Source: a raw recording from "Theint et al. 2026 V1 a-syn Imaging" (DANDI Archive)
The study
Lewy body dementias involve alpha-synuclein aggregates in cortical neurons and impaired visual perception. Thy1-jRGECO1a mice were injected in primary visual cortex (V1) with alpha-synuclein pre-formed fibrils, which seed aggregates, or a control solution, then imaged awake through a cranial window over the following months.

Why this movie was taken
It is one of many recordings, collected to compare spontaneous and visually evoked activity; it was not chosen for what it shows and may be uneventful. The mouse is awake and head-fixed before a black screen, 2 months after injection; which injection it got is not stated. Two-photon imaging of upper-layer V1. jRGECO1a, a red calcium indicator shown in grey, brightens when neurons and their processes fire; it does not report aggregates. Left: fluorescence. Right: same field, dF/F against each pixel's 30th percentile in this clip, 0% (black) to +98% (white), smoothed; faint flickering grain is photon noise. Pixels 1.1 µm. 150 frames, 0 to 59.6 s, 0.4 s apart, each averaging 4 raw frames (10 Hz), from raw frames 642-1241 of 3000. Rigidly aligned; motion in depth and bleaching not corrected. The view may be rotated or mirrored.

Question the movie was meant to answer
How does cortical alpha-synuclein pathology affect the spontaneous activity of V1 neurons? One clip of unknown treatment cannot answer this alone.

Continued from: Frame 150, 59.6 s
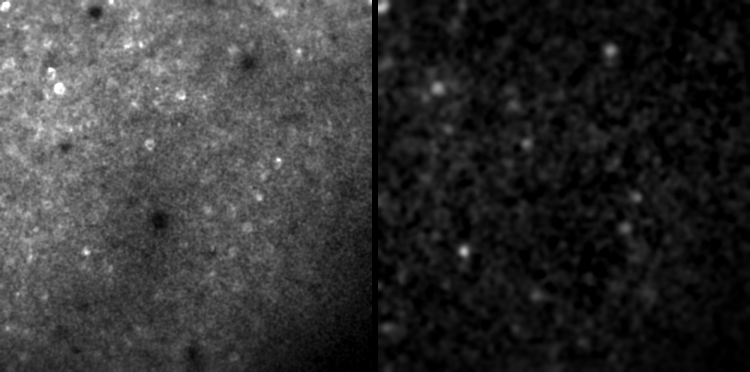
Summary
Pyramidal neurons in upper-layer V1 receive recurrent, thalamic and arousal-related input. Spikes admit calcium, which brightens jRGECO1a until it is cleared, with a half-decay of 0.11–0.18 s in Thy1-driven lines (PMC6181368). In this awake mouse facing a black screen, V1 stayed sparsely active, with strong signals passing among changing small sets of neurons; the largest group was about sixteen somata (42.4 s). Most bursts were brief, but a few neurons returned again and again. The neuron beside an upper vessel fired strongly at 10.0–11.2, 29.6–30.0 and 36.8–37.2 s, a mid-field neuron at 37.2, 42.4, 44.4, 45.6, 46.4, 55.2 and 57.2 s, and an upper-edge neuron at 0.4, 48.0–52.0 and 55.2–58.0 s. Broader neuropil rises at 2.8, 9.2, 24.4, 41.2 and 45.2–46.0 s alternated with quiet spells near 10.4, 30.0 and 54.0 s. The rapid field-wide falls, up to 12% in 0.4 s, are fast enough for calcium clearance and left resting cells' contrast nearly unchanged, so shared neural drive is the likelier main cause; small depth shifts may add to them. A slight plane change is probable from about 45 to 51 s. No synchronous burst recruited most somata.

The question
The movie does not answer how alpha-synuclein pathology affects spontaneous activity. It shows what that activity looked like in one mouse: sparse, cell-specific firing (10.0, 29.6 and 59.6 s) with occasional modest group activity (37.6, 42.4 and 45.2 s). Clips from two other mice of unknown treatment were similarly sparse and had equally fast field-wide falls. In another fibril model, somatosensory neurons were more active and more synchronous nine months after a striatal injection (PMC8643497), but sustained signals (48.0–52.0 s) and repeated bursts (20.8 and 23.2 s) here are too few to indicate hyperexcitability, and quiet spells do not indicate silencing. The treatment is unknown and aggregates are invisible. An answer needs event rates and correlations per neuron, compared across fibril-injected and control mice, with depth motion and arousal measured.

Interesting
1. Adjacent neurons fired separately. One upper-middle neuron peaked at 42.4 s; its neighbour flared at 44.8–45.2 s while it stayed quiet. Three close lower-field neurons also took turns (56.8–59.6 s). They may receive different inputs or differ in excitability. I am fairly confident of the timing, not the cause. Longer recordings with paired electrophysiology or holographic stimulation could test this.

2. Some neuropil rises were regional. At 37.2–37.6 s the neuropil rose by more than 10% around three neurons that burst within 0.4 s of each other, but by only a few percent over most of the field, and a weaker version recurred at 57.2 s. Clustered axonal input or the processes of the firing cells could cause this; a tilt of the tissue is less likely but not excluded. Confidence in the local pattern is good, in its source low. Imaging axons in a second colour with a calcium-independent reference could separate these.

3. High resting brightness did not predict activity. The bright mid-field neuron was quiet for most of the first 35 s, then burst at least seven times, while two bright cells in the upper field stayed steady throughout. Indicator stored in lysosomes raises resting fluorescence (PMC4846379), but high resting calcium or tonic firing would be hidden by a within-clip baseline. Lifetime-based calcium imaging or targeted recording, then aggregate staining of the same cells, could test it.

